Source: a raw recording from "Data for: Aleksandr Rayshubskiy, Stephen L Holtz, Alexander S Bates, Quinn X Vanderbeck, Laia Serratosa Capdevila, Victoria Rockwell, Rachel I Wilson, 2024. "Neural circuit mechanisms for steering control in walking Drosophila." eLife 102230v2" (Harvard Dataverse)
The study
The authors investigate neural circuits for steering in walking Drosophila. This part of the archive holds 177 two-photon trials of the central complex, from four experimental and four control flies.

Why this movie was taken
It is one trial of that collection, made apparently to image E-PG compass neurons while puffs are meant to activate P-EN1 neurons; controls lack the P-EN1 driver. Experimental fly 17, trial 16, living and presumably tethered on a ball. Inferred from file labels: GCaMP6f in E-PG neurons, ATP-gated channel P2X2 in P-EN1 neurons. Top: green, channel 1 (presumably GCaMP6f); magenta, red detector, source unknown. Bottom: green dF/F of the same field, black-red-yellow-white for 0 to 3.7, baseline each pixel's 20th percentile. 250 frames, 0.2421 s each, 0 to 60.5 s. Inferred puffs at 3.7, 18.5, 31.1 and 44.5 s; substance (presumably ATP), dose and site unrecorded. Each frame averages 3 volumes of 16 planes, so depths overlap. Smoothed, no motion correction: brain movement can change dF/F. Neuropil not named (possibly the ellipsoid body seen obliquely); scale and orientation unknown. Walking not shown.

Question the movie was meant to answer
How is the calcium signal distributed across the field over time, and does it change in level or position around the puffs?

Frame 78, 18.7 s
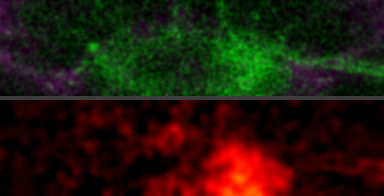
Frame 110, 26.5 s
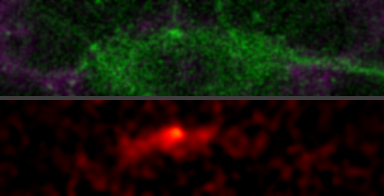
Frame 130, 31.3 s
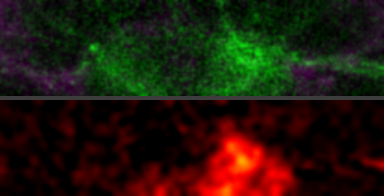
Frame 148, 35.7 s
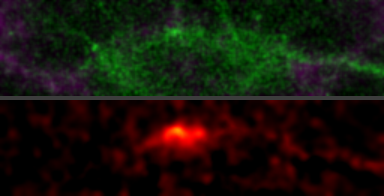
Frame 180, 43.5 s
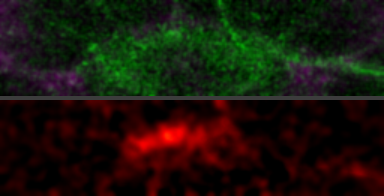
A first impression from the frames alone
After a puff, the E-PG bump starts across the flank, slides down the ring, then either returns or crosses. Seen: at 31.3 s and 44.7 to 44.9 s the new activity spans the flank. Its strongest part then lies at or near the field edge (32.8, 45.9 s). Puff 2 also reaches the edge by 19.0 s and is back at mid-flank by 20.7 s. Activity then sits higher, under the flank neurite, after puffs 2 and 3 (22.4, 34.5 s), whereas after puff 4 it appears at the base of the opposite flank (46.2 s). Established: unequal left-right P-EN drive rotates the bump. Inference: the puff may both place the bump and push it in one direction, and the network then either snaps back or is carried past a point of no return. A fixed placement alone would not predict the downward slide.

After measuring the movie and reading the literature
Puff drops fly's compass bump at one spot
In two flies, all 14 chemical puffs made activity in the brain's compass ring appear at a spot fixed for each fly, as the source paper reports, but the suggested steady push along the ring was seen after only 4 of 7 puffs in one fly, amounted to a few degrees, and was no bigger than the ring's ordinary movement.

The fly's compass is a ring of E-PG neurons in which one patch of activity marks heading. A puff of ATP excites P-EN1 cells, which normally turn the compass. The first reader saw the patch appear on one flank, slide down, then return or cross the bottom, and proposed a push with a point of no return.

The push fails its main test. It needs a consistent early direction. On raw fluorescence the flank centre moved down by 3 to 7.5 degrees after 4 of 7 puffs in fly 17, not at all after 2, and the other way after 1; across the seven the mean is about zero, p 0.58. In fly 23 six of seven puffs drift the opposite way. The same measure does detect a shift put in on purpose, so it is not blind, and moves of 7 degrees in 0.7 s are common without any puff. One pattern growing and shrinking carries at least 98.5% of the response in all seven puffs. In favour of a slide, the upper flank rises first in 5 of 7, by half a frame after puff 4. Turning, unequal decay of wedges and overlapping depths cannot be separated from this: walking and single planes are not supplied.

What is seen clearly is placement. In all 14 puffs of two flies the patch is at a site fixed for that fly, and 10 of these puffs had a measurable patch elsewhere just before. Two controls show no such locking, one of them too dim to weigh much.

The different exits are also seen. In fly 17 the patch leaves upward after 6 of 7 puffs and crosses the bottom after 1; fly 23 gives 3 clockwise, 1 anticlockwise and 3 no exit. The crossing takes about two frames, and each frame averages three volumes, so a jump between sites would look the same. Returning patches had gone about as far as the crossing one, but one crossing beside a cropped field cannot settle a threshold.

The source paper (PMC12279373) reports the fixed jump location and returns by either direction in 40% of trials, linked to compensatory turns usually taking the shortest way. Puff 4 does not fit that average: it took the longer way home. So turning is an inference at about 50%, not a result.

What remains as new is a few-degree shift after some puffs of one fly, which did not hold up. This is a known effect, correctly seen, with an unsupported extra mechanism.

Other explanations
1. Directional push by unequal P-EN drive (first reader). Tests needed: consistent early direction (run; failed, 4 of 7, p 0.58, opposite in fly 23), and removal of turning (cannot be run). For: positive intervals in 4 of 7, upper flank first in 5 of 7, puff 4 by half a frame. About 8%.
2. Unequal wedge strength or decay, and depths overlapping. For: one pattern carries 98.5-99.6%; upper-flank ROI peaks +2, lower +3 frames after puff 3. Against: puff 4's ratio rise to 1.45 is larger than the others and precedes a real crossing. About 45% for the residual shift.
3. A small turn or spontaneous bump movement within 1.5 s. For: 7 deg moves are commonplace at non-puff times. Not separable without walking. About 42%.
4. Point of no return set by excursion. Returning puffs reached 161 (puff 1, early; 156 later), 147 and 146 deg, the crossing one 148. Only 1 crossing in 7, and the field edge compresses these angles, so this is weak evidence against, not a refutation. About 5%.
5. Brain movement. In-plane shifts are small; movement in depth cannot be tested. About 5%.

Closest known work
PMC12279373 (opened): same experiment and archive; same fixed location, return or no return, two return directions; no slide analysis in the passages read. It credits Green et al. 2019 for the jump and return; searches did not find that paper, so it is known here only through this citation. PMC5440168 (opened at passages): P-EN activation excites E-PG ex vivo, P-EN bump leads E-PG in turns; no in-vivo jump. PMC10881397 (opened at passages): ATP/P2X2 on PFL2 cells causes turns; other cells, no E-PG jump. PMC10881393 (opened for terms, no match). Left as new: at most the few-degree early shift, which did not hold up.

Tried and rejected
In-plane brain motion. Excursion threshold: not supported, but weakly tested. Blending with the prior bump: after pre-puff subtraction +11 and +13 deg ring-vector shifts remained for puffs 3 and 4, so it does not explain those. Moving the assumed centre by -4 or +6 px left puffs 3 and 4 positive and puff 1 reversed. Neurite spots near the side tract: peak at +4 to +6 frames, later than lower-flank neuropil after several puffs, equally explained by slower kinetics. First version said both flank parts rise together; the interpolated test shows half a frame or more of difference after puffs 1 and 4. Not run, impossible here: walking regression, per-plane data, depth motion. Averaging 3 volumes and 16 overlapping planes per frame could make a jump between two sites look like a one-frame slide or two-lobed frame (frame 191), and could mix depths on the flank. Circular-shift nulls are few independent samples. Searches for early bump creep found none.

